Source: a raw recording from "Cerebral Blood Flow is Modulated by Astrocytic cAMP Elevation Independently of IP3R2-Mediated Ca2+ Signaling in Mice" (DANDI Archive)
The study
The authors ask whether a rise in cAMP in astrocytes, the cells that wrap the brain's blood vessels, changes vessel diameter, and whether that needs calcium release through the IP3 receptor type 2. bPAC, a bacterial enzyme that makes cAMP under blue light, was expressed in mouse cortical astrocytes by AAV.

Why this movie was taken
It is one of many recordings of bPAC and control mice given blue light; it was not chosen for what it shows and may be uneventful. An awake 10-week-old female bPAC mouse is filmed over somatosensory cortex from above with a one-photon macroscope. Left: fluorescence of a red astrocytic calcium indicator (brighter when calcium rises); vessels are dark, single cells are not resolved. Right: smoothed change from the first 14 s (mid-grey none, white brighter, black dimmer; -47.8% to +47.8%). Blue light is on from 14.2 to 15.2 s; an even flash then is light leaking into the camera. Blood volume, movement and bleaching also alter brightness; motion and bleaching are uncorrected. The excerpt covers 0 to 89.4 s, about 0.6 s per frame (3 raw frames averaged). Scale not recorded; orientation may be rotated or mirrored.

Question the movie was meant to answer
Does the astrocyte calcium signal or the appearance of the vessels change after the blue-light pulse, and if so when, where and in which direction?

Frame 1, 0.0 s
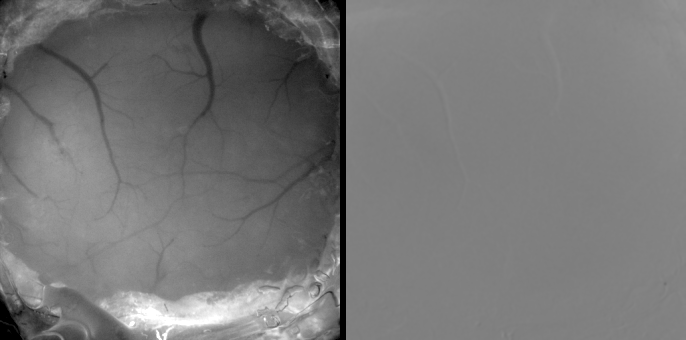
Astrocytes fill the cortex beneath this window and wrap its penetrating arterioles, capillaries and venules with endfeet. At rest they clear potassium and glutamate, and their calcium fluctuates as neuromodulators such as noradrenaline drive IP3-dependent release from the endoplasmic reticulum, largely through IP3 receptor type 2. Other work suggests that endfeet can release both dilators and constrictors, so the effect of astrocyte activity on vessel tone is debated. Here blue light will make bPAC produce cAMP directly inside astrocytes, bypassing their receptors, to test whether cAMP alone can recruit calcium and alter vessel calibre.

The tissue is now in its unstimulated state, 14 s before the pulse. The indicator gives a diffuse glow pooled from many astrocytes and their processes, while surface vessels stand out dark, mainly because haemoglobin absorbs light. The wide trunks that taper into fine branches are probably veins, though shape alone cannot settle this. The change map is almost uniformly neutral, so astrocyte calcium sits close to its pre-stimulus average, with no local hot spot. Faint brighter lines follow the two largest trunks; these vessels may be slightly narrower or hold less blood than their baseline average, but a small brain shift would look similar.

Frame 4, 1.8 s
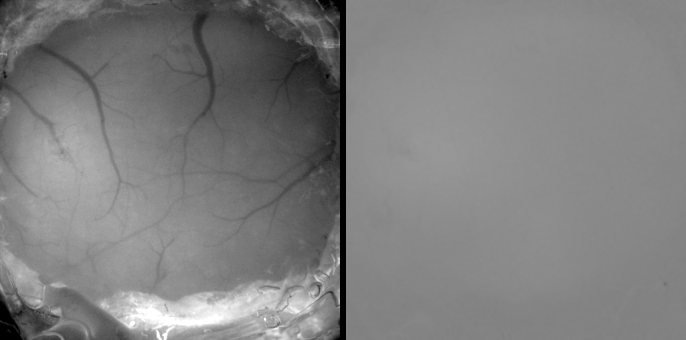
The cortex remains in its unstimulated state, and the main event is probably a small movement of the awake animal's brain. The bright lines along the large trunks sharpen at 0.6 s, some with a darker edge alongside, then vanish together by 1.2 s. Several vessels changing at once and recovering within about half a second suits tissue displacement better than a change in tone, since smooth muscle usually needs longer and veins have little of it. The earlier suggestion of narrower or emptier trunks is therefore less likely.

As the lines disappear, the parenchyma becomes very slightly and diffusely brighter, most on the side where the indicator is strongest. Astrocyte calcium may be starting to rise spontaneously, perhaps with noradrenaline released as the mouse moves, but a change in focus or blood volume could do the same. Because blue light has not been given, bPAC cannot explain it.

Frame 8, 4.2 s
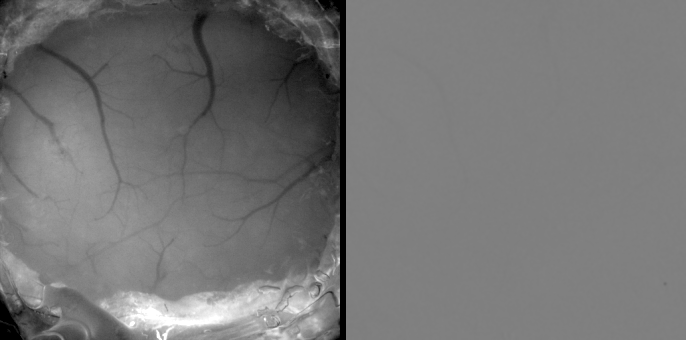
The astrocyte network settles back to its resting level: the diffuse brightening of about 5% persists at 2.4 s, then fades across the cortex until the parenchyma is almost neutral at 4.2 s. If it was calcium, this was a small, brief fluctuation shared by many astrocytes, with pumps probably returning calcium to the endoplasmic reticulum and out of the cell. Noradrenaline-driven astrocyte calcium events in awake mice are usually larger and often outlast this one, so a passing change in focus or blood volume remains at least as likely.

A thin oblique vessel darkens by roughly 20% relative to the large trunks from 1.8 to 3.0 s and recovers by 4.2 s. It probably filled briefly, as an arteriole would about two seconds after the animal moved, although it is too thin for its width to be measured. The large trunks show thin paired edges at 3.6 s, weaker by 4.2 s, which suits another slight brain movement; their calibre shows no clear change. bPAC has not yet been activated.

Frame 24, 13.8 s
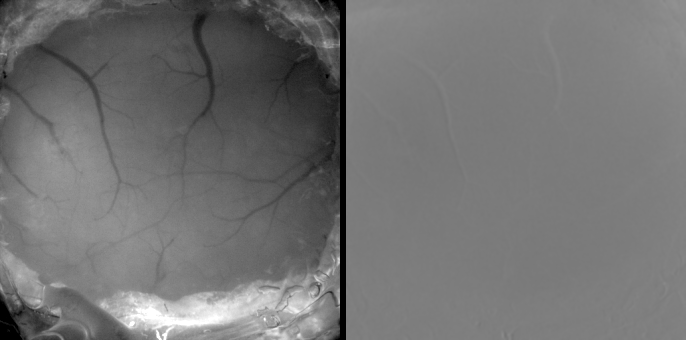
The cortex drifts spontaneously before any light is given. After a faint brightening of 2 to 3% around 7.2 s, the parenchyma dims from 9.0 s, is darkest near 12.0 s at about 5% below average, and has partly recovered by 13.8 s. The dimming is shared across the window, strongest on the side with the strongest indicator (about 6%) and weaker on the opposite side (about 4%). Blood volume probably rose in the small vessels, since extra haemoglobin absorbs excitation and emitted light. In awake mice such swings follow arousal or movement, with the vascular response lagging by seconds. A fall in resting astrocyte calcium would look similar, and this single signal cannot separate them. A small patch near one vessel's end dims less than its surroundings, too weakly to call local calcium release.

At 13.8 s the brain shifts slightly, drawing bright lines along several trunks and faint edges at the bone margin, so movement explains these lines better than constriction. bPAC is still unstimulated, so any later response must exceed this drift.

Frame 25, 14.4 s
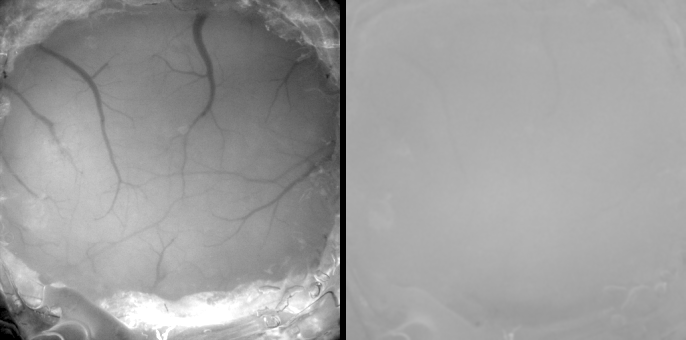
BPAC in the astrocytes is now being activated: blue light excites its flavin, and its cyclase begins converting ATP into cAMP, probably within a fraction of a second. The movie cannot show this step, because the indicator reports calcium rather than cAMP. The cortex jumps to about 18% above baseline and the bone rim to about 11%, mainly because stimulation light leaks into the camera; a control mouse of the same study shows a flash of similar size. It therefore cannot be read as astrocyte calcium release. Any calcium change beginning now is hidden beneath it.

The large trunks turn from faintly bright to slightly darker than the parenchyma in the change map. Haemoglobin absorbs blue light strongly, so blood probably returns less of the flash than the surrounding tissue; the calibre of the trunks shows no clear change. Small patches near the window's edge brighten slightly more than the cortex around them, probably because they scatter blue light or autofluoresce, rather than marking local astrocyte activation.

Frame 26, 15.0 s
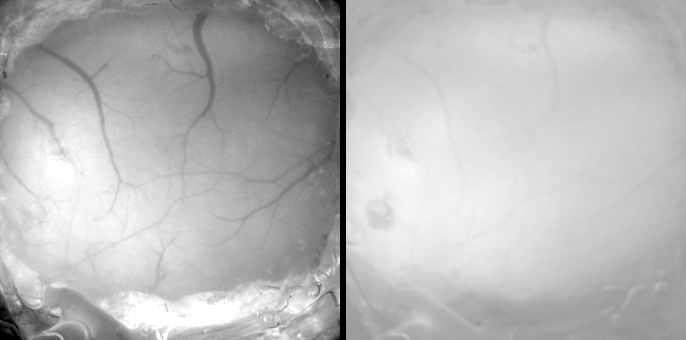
The astrocytes begin a widespread calcium rise, very probably within about a second of light onset, as bPAC makes cAMP. The cortex climbs from about 18% to about 36% above baseline, while the bone hardly changes, near 12%. In a control mouse of the same study the flash is already shrinking at this moment, so the climb is not leak. The largest fractional gain, above 40%, falls on the side with the strongest indicator signal, whereas an even leak would add proportionally least there; the opposite side reaches only about 27%. Blue light can directly excite or photoactivate some red indicators, so the signal's persistence after the pulse will be the better test.

The rounded patch near the window edge now lags its surroundings after slightly exceeding them, at about 34% against 40%. This supports the earlier idea that it scatters or autofluoresces, and perhaps has somewhat fewer indicator-bearing astrocytes. A second dim patch lies at a vessel's end. The vessels lag too, as expected where blood masks the indicator, and show no clear change in calibre. Calcium could come from IP3 receptor stores or enter from outside; this movie cannot tell.

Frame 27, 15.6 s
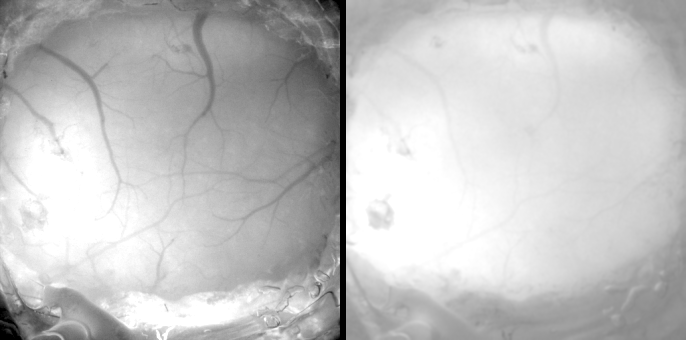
Calcium in the astrocytes is now very probably rising on its own: the pulse has ended and the leak has gone, yet the cortex keeps brightening to about 40% above baseline. In a control mouse of the same study, the signal is already back at its pre-light level at this moment, so neither leak nor lasting photoactivation is likely to carry the rise. The parts of the rim that lose the flash fall sharply, while most bone stays about 10% up, probably because it scatters light from the brightened cortex. The side with the strongest indicator signal now exceeds the map's +47.8% ceiling, so its peak cannot be read; the opposite side is about 32% up and still climbing. Most astrocytes seem to be recruited together rather than by a slow wave.

In cultured neurons, cAMP made by bPAC peaked about 1.2 s after a brief flash and took about 10 s to fall by half [PMC8522238], so cAMP is probably still high. It could act through PKA, or through Epac and phospholipase C, to promote calcium release from stores.

The rounded patch stays below its sharply brighter surroundings but also rises to about 40%, so it responds less, not little. Vessels remain comparatively dim, with no clear change in calibre.

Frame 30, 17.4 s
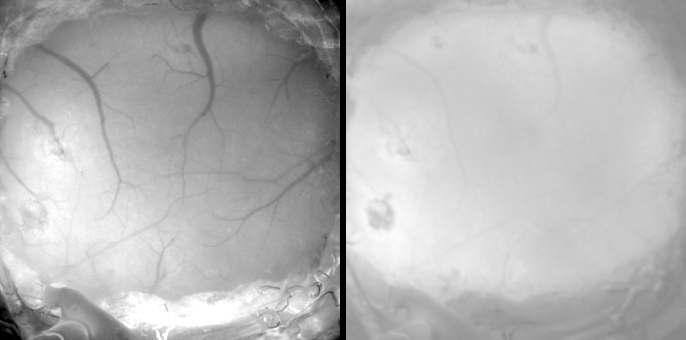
The astrocyte calcium signal peaks around 15.6 to 16.2 s and is now falling, though it remains far above the pre-light drift. The central cortex drops from about 41% to 29% above baseline, almost all after 16.2 s. The side with the strongest indicator stays highest but is again mostly below the map's ceiling; the opposite side also peaked, at about 36%, at 16.2 s. In cultured neurons bPAC's cAMP takes about 10 s to fall by half [PMC8522238], so calcium is probably not simply tracking cAMP: inactivating release channels and calcium pumps could already outpace influx and release. Some red indicators give a brief calcium-independent rise after blue light [PMC4846379]. However, a control mouse of the same study keeps no such signal after the pulse, so photoactivation probably contributes little.

The decline is greatest centrally and least toward the rim. Extra blood in small vessels may therefore be adding to the fall, but calcium clearance would look similar. Surface vessels lose some contrast in the change map as the surrounding parenchyma dims, without a clear change in calibre. The rounded patch still lags.

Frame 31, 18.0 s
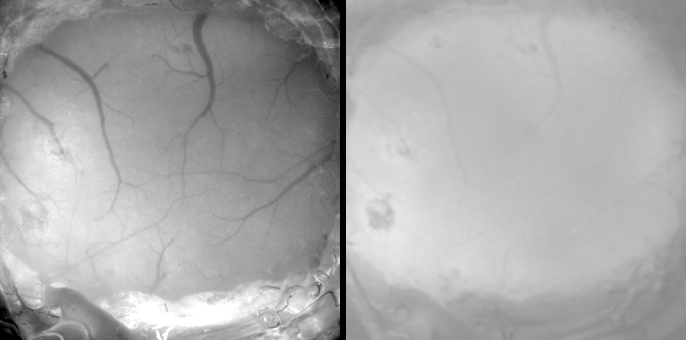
Astrocyte calcium probably continues to fall across the whole cortex, as pumps return it to stores or extrude it faster than release and influx supply it. Within 0.6 s the centre drops from about 29% to 23% above baseline, and the side with the strongest indicator falls by a similar six to seven points while staying highest. This shared loss, with no travelling front, suits cells that were recruited together and are now recovering together. It fits a simple blood-volume rise focused on the centre less well, although blood could still contribute.

The rounded patch falls with its surroundings, from about 34% to 29% while they go from 42% to 35%. It therefore keeps about the same share of their signal, about four-fifths, as it did in the small dimming before light. A fixed dilution by scattered or background light, or a modestly lower density of indicator-bearing astrocytes, explains this better than unresponsive cells. The large trunks remain slightly dimmer than the parenchyma, without a clear change in calibre, so any cAMP effect on their tone is not yet visible.

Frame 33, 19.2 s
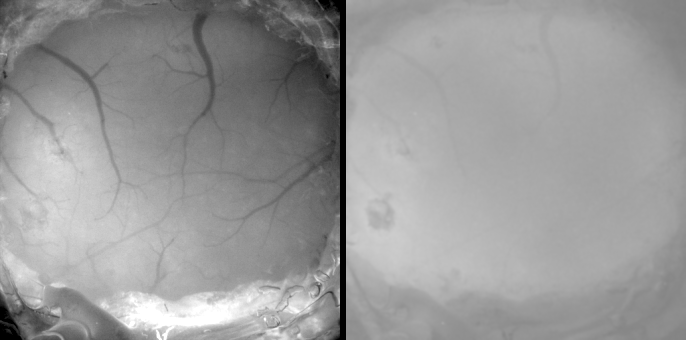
Astrocyte calcium probably keeps falling toward rest, as SERCA pumps refill the endoplasmic reticulum and plasma-membrane pumps and exchangers export calcium. Over 1.2 s the central cortex drops from about 23% to 15% above baseline, and the side with the strongest indicator from about 30-35% to 20-26%. Both regions lose roughly a third of their remaining signal, steadily and without a front, as expected if astrocytes everywhere clear calcium at a similar rate. The fall halves the response within about 3 s of its peak, as in two further recordings of this mouse, so the time course is reproducible. Fading indicator photoactivation could give a shared decay too, but the control mouse shows none after the same pulse.

If bPAC's cAMP still persists, as other work suggests, it is not holding calcium at its peak. The rounded patch loses contrast as its surroundings dim. The large trunks stay slightly darker than the parenchyma, without a clear change in calibre.

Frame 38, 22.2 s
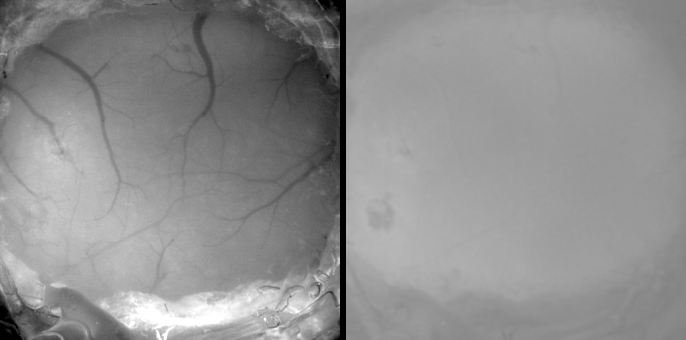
Astrocyte calcium is probably still returning toward rest, but the fall pauses. The central cortex stalls near 14 to 15% above baseline from 19.8 to 21.6 s, with a slight bump at 21.0 s, then drops to about 11% by 22.2 s; the side with the strongest indicator behaves alike. A steady slowing of the pumps would not produce such a plateau. The brain shifts slightly at 19.8 to 20.4 s, just before the bump, so a small arousal-linked calcium release or a brief change in blood volume probably delayed the fall; persisting cAMP could also sustain some release. The change is shared, without a front.

The large trunks nearly merge with the parenchyma in the change map as the surrounding signal fades, and keep their calibre. The thin oblique vessel does the opposite: it absorbs roughly 30% more light than before the pulse, relative to the trunks, at 21.6 to 22.2 s. It is probably an arteriole filling, and it did the same after movement before light, so cAMP need not be the cause; its width is too small to measure. The rounded patch still lags in proportion.

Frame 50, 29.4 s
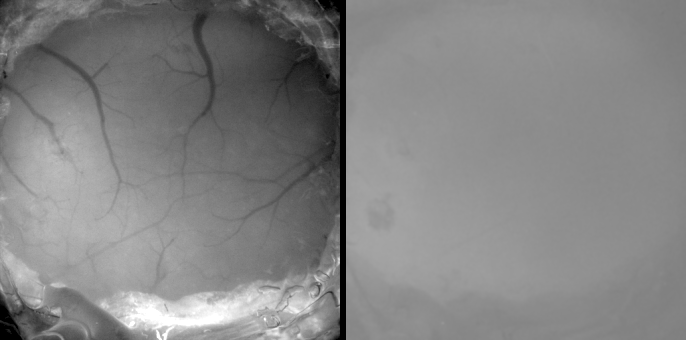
Astrocyte calcium probably continues its slow return toward rest, but the recovery is uneven. The cortex dims to about 8% above baseline at 24.6 s, brightens to about 12% by 26.4 s, then dims again, leaving the centre roughly 6% above baseline at 29.4 s and the side with the strongest indicator near 10%. The residual signal is now close to the size of the drift seen before light.

The rebound is shared across the window and follows a slight brain shift at 25.2 to 25.8 s, which draws thin bright lines along the large trunks that then fade. This pairing resembles the event in the first two seconds, so arousal with movement, or a passing fall in blood volume, explains it at least as well as renewed calcium release driven by lingering cAMP.

The oblique vessel darkens again, by about 30% relative to the trunks at 25.8 to 27.6 s, and shows as a dark line in the change map. Darkening after movement, as before the light, suits an arteriole dilating with arousal better than a direct bPAC effect, though it has not fully returned between episodes. The trunks keep their calibre within a few percent. The rounded patch loses contrast as its surroundings dim.

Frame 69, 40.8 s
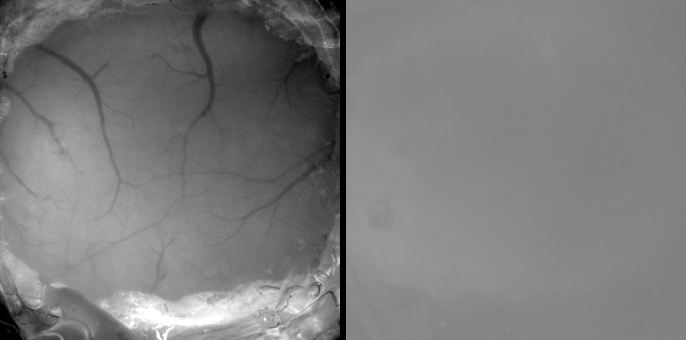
The astrocyte calcium signal dips, then passes through a second rebound. After wavering near 5% to 34.2 s, the whole cortex climbs to about 11% above baseline by 36.6 s, then dims until the centre is only about 2% up at 40.8 s. The brain shifts at 34.8 to 35.4 s, just as the rise begins, so an arousal-linked calcium event or a brief fall in blood volume explains it as well as lingering cAMP. In other work, locomotion raises even a calcium-insensitive fluorescent protein's signal through blood changes [PMC12119086].

The oblique vessel darkens by roughly 50% relative to the trunks at 37.2 to 38.4 s, two to three seconds after the movement, then eases to about 25%. This timing supports an arteriole dilating with arousal.

One large trunk changes differently. Along its widest stretch the dark column narrows by about 8%, starting with the movement and remaining after the brain has moved back, while the next stretch of the same vessel keeps its width. A probable vein is therefore narrowing or emptying locally. In other work, large draining veins lose haemoglobin at locomotion onset [PMC11931294], though whether this lasting change is related is a guess. The rounded patch fades into its surroundings.

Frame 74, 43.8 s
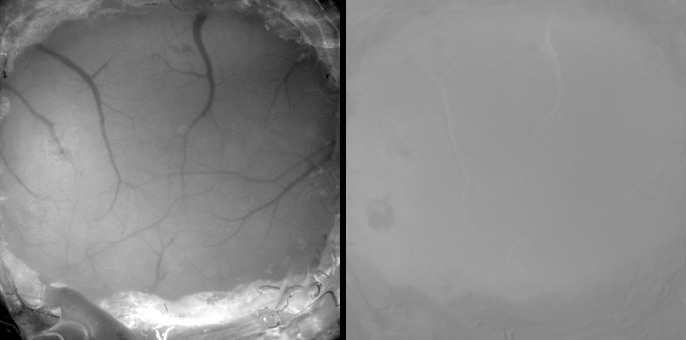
Astrocytes across the cortex probably enter another calcium rise, similar in size to the previous one. The signal barely changes to 41.4 s, then climbs everywhere until the centre is roughly 9% above baseline at 43.8 s, with no front and less gain over the bone. Because the pulse ended nearly half a minute earlier, and the brain shifts from 42.6 s as the rise begins, arousal-linked noradrenaline is a likelier trigger than bPAC, although lingering cAMP could make the cells more responsive. In other work an air puff to the face releases noradrenaline and raises astrocyte calcium without a detectable cAMP change [PMC6981284]. The rounded patch regains contrast, again in proportion to its surroundings, which does not exclude falling blood volume.

Bright lines follow the trunks while the brain is displaced. Beneath them, the widest stretch of one trunk has narrowed further, to about 13% below its pre-light width, while its next stretch and the middle of the other large trunk keep theirs to within a few percent. A shift of the whole brain cannot narrow one stretch alone, so this probable vein is locally narrower or emptier. Pressure on the vein as the brain moves and a loss of venous blood are both possible.

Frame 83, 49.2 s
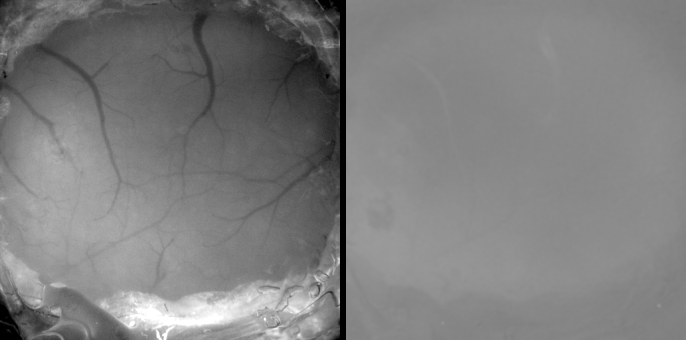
The latest astrocyte calcium rise probably reverses within about a second of its peak. The cortex reaches about 10% above baseline at 44.4 s, falls to 6% by 46.2 s, holds near 7% to 48.0 s as the brain shifts again, then dims until the centre is about 4% up at 49.2 s, with the rim and the side with the strongest indicator somewhat higher. Pumps returning calcium to stores could explain this. However, arousal-linked blood filling small vessels some seconds after the rise may also contribute: the oblique vessel darkens to about 40% beyond its pre-light level, relative to the trunks, at 45.0 s and again at 49.2 s, each about two seconds after a movement. That again suits an arteriole dilating with arousal. The rounded patch loses contrast as its surroundings dim.

The trunk lines fade by 45.6 s, return sharply at 46.8 s, gain a dark edge at 47.4 s and fade by 48.0 s, so these lines are brain movement. The faint, broad streak that remains in the widest stretch of one trunk is not: that stretch stays about 10 to 13% narrower than before light with the brain nearly back in place, so the narrowing persists rather than flickers.

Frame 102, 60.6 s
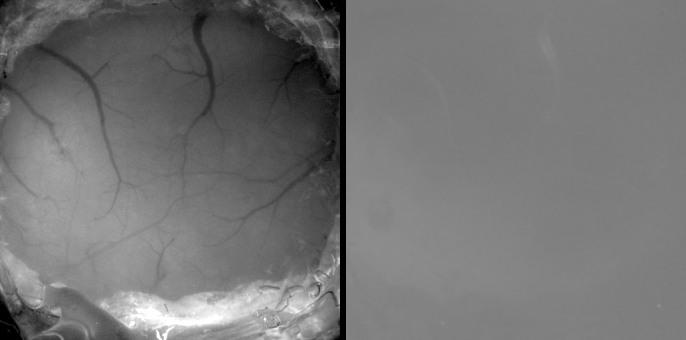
Astrocyte calcium probably returns close to its resting level through two more small fluctuations. The cortex dims to about 1% above baseline at 52.2 s, rises to 5% at 54.0 s, dims again by 56.4 s, rises to 4% at 58.2 s, and leaves the centre at baseline at 60.6 s, with only the side with the strongest indicator a few percent up. Each rise follows within two seconds of a slight brain shift, at 52.2 to 52.8 s and 56.4 s, so arousal or movement probably drives them. The rounded patch almost merges with its surroundings. Slow bleaching or extra blood could also lower the signal, so "near baseline" does not prove calcium has fully recovered. These small swings are no larger than the drift before light.

The oblique vessel darkens again, to about 50% beyond its pre-light level relative to the trunks at 58.8 s, two to three seconds after the second shift, and then eases. The trunk lines sharpen at 52.8 s with edges in the bone, so that episode is brain movement. The broad streak in one trunk marks a real change: its widest stretch is now about 15% narrower than before light, most at rest as well as during shifts, while its next stretch is unchanged.

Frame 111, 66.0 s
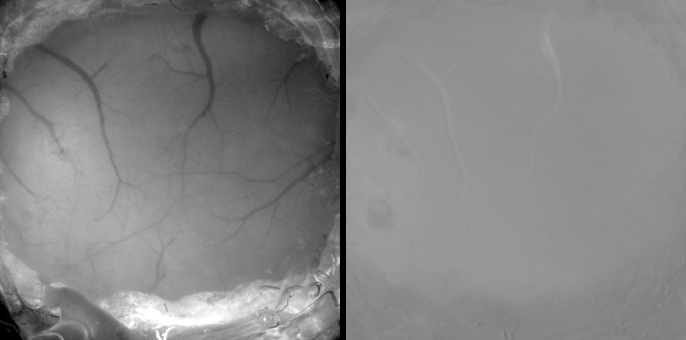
Astrocytes across the cortex probably begin another calcium rise. After staying 1 to 2% below baseline to 64.2 s, the whole parenchyma brightens at 64.8 s, then climbs to roughly 7% above baseline by 66.0 s, with no visible front and less gain over the bone. The side opposite the strongest indicator gains at least as much as it, unlike the response to light. The rounded patch and the smaller one at a vessel's end regain contrast as their surroundings brighten, although a fall in blood volume could add to the signal.

The brain shifts as the rise starts at 64.8 s, sharpening the trunk lines and bone-margin edges, so the mouse probably moved. This timing fits arousal-linked noradrenaline driving calcium release better than a direct bPAC effect about 50 s after the pulse, though lingering cAMP might enhance it.

By 66.0 s bright lines follow several vessels, mostly from this movement. The trunk with the persistent streak also narrows a little more along its widest stretch, from about 14% to 17% below its pre-light width. The oblique vessel has not yet responded.

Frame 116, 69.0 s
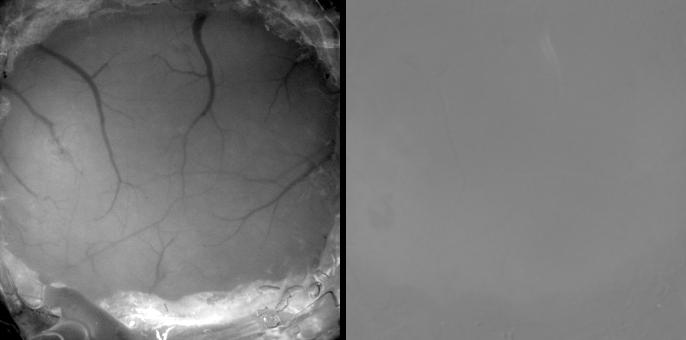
The rise peaks and then collapses, probably because astrocyte calcium is clearing while arousal-linked blood fills the small vessels. The cortex holds near 8% above baseline at 66.6 to 67.2 s, then dims in every later frame, leaving the centre about 1% and the rim about 2% up by 69.0 s, with the side of the strongest indicator a little higher. Most of the excess goes in under 2 s almost everywhere, proportionally faster than after the blue light, so calcium clearance alone is less likely. The oblique vessel gives blood filling little support this time, since it does not darken beyond its recent level. The rounded patch fades with its surroundings.

Most trunk lines fade by 67.8 s as the brain moves back, and one large trunk becomes very faintly darker than the parenchyma by 69.0 s, too little to call refilling. The persistent streak in the other trunk resolves into thin parallel streaks, one along each side, as expected when both walls have moved inward. That stretch is now about 18% narrower than before light, its narrowest so far, while the next stretch keeps its width. A sideways shift would instead leave one bright and one dark edge.

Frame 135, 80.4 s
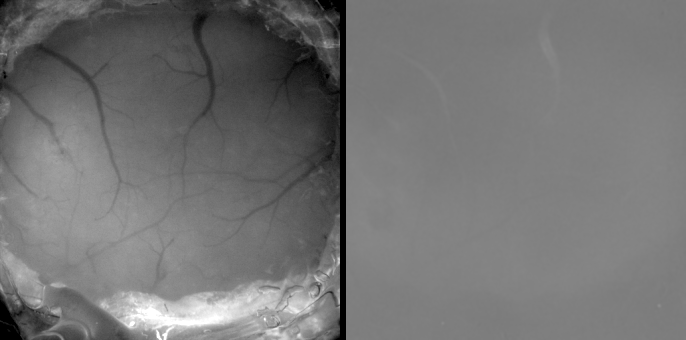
The astrocyte network probably stays near rest, with more small, shared fluctuations. After a slight brightening at 70.8 to 71.4 s the cortex dims to 2 to 3% below baseline by 75.0 s, rises to about 4% at 77.4 to 78.6 s and is near baseline again at 80.4 s. The rounded patch stands out as its surroundings brighten and fades as they dim. Slight brain shifts at 75.6 to 76.2 s and at 78.6 s, with trunk and bone edges, show that the animal probably moved. A small arousal-linked calcium rise followed by blood filling could explain the swing: the oblique vessel, back near its pre-light darkness at 77.4 s, is about 40% darker relative to the trunks by 79.8 to 80.4 s. The parenchymal swing is no larger than the drift before light and gives no sign of a late bPAC response.

The widest stretch of one trunk remains about 15 to 18% narrower than before light even when the parenchyma is neutral and the brain is nearly in place. This probable vein is therefore lastingly narrower or emptier there, rather than displaced. The other trunk is faintly bright again by 70.8 s, so its darkening at 69.0 s was brief.

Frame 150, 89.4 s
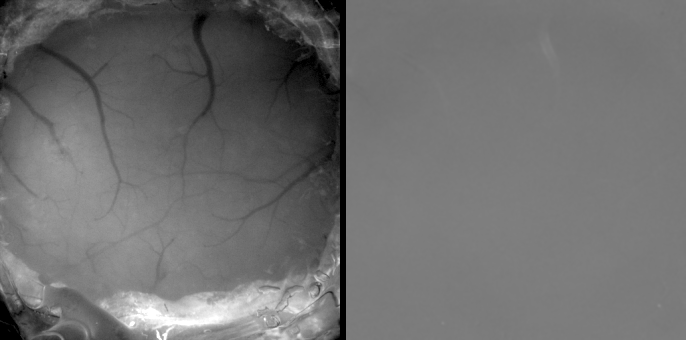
The astrocyte network ends the recording near rest. The cortex dims from 81.6 s to about 5% below its pre-light average by 83 to 85 s, recovers to baseline at 88.2 s and ends about 1% below it. The side with the strongest indicator loses its last excess, and the rounded patch no longer stands out. Extra blood in small vessels, bleaching or slightly lower calcium could each explain the dip, which is no larger than the drift before light.

The oblique vessel returns toward its pre-light darkness. The widest stretch of one trunk is still about 13 to 17% narrower than before light, although the brain is back in place, so this probable vein has narrowed or emptied locally. Two further recordings of this mouse show no lasting narrowing of that stretch, so bPAC is an unlikely cause.

Overall, the only response tightly linked to the light is the widespread brightening that peaked within about a second of the pulse's end and decayed over some ten seconds. It was probably astrocyte calcium. Further bPAC recordings repeat it and a control mouse lacks it, which supports cAMP as the trigger, although one control is thin evidence. The later rises, including those at about 36, 44 and 66 s, follow movement.

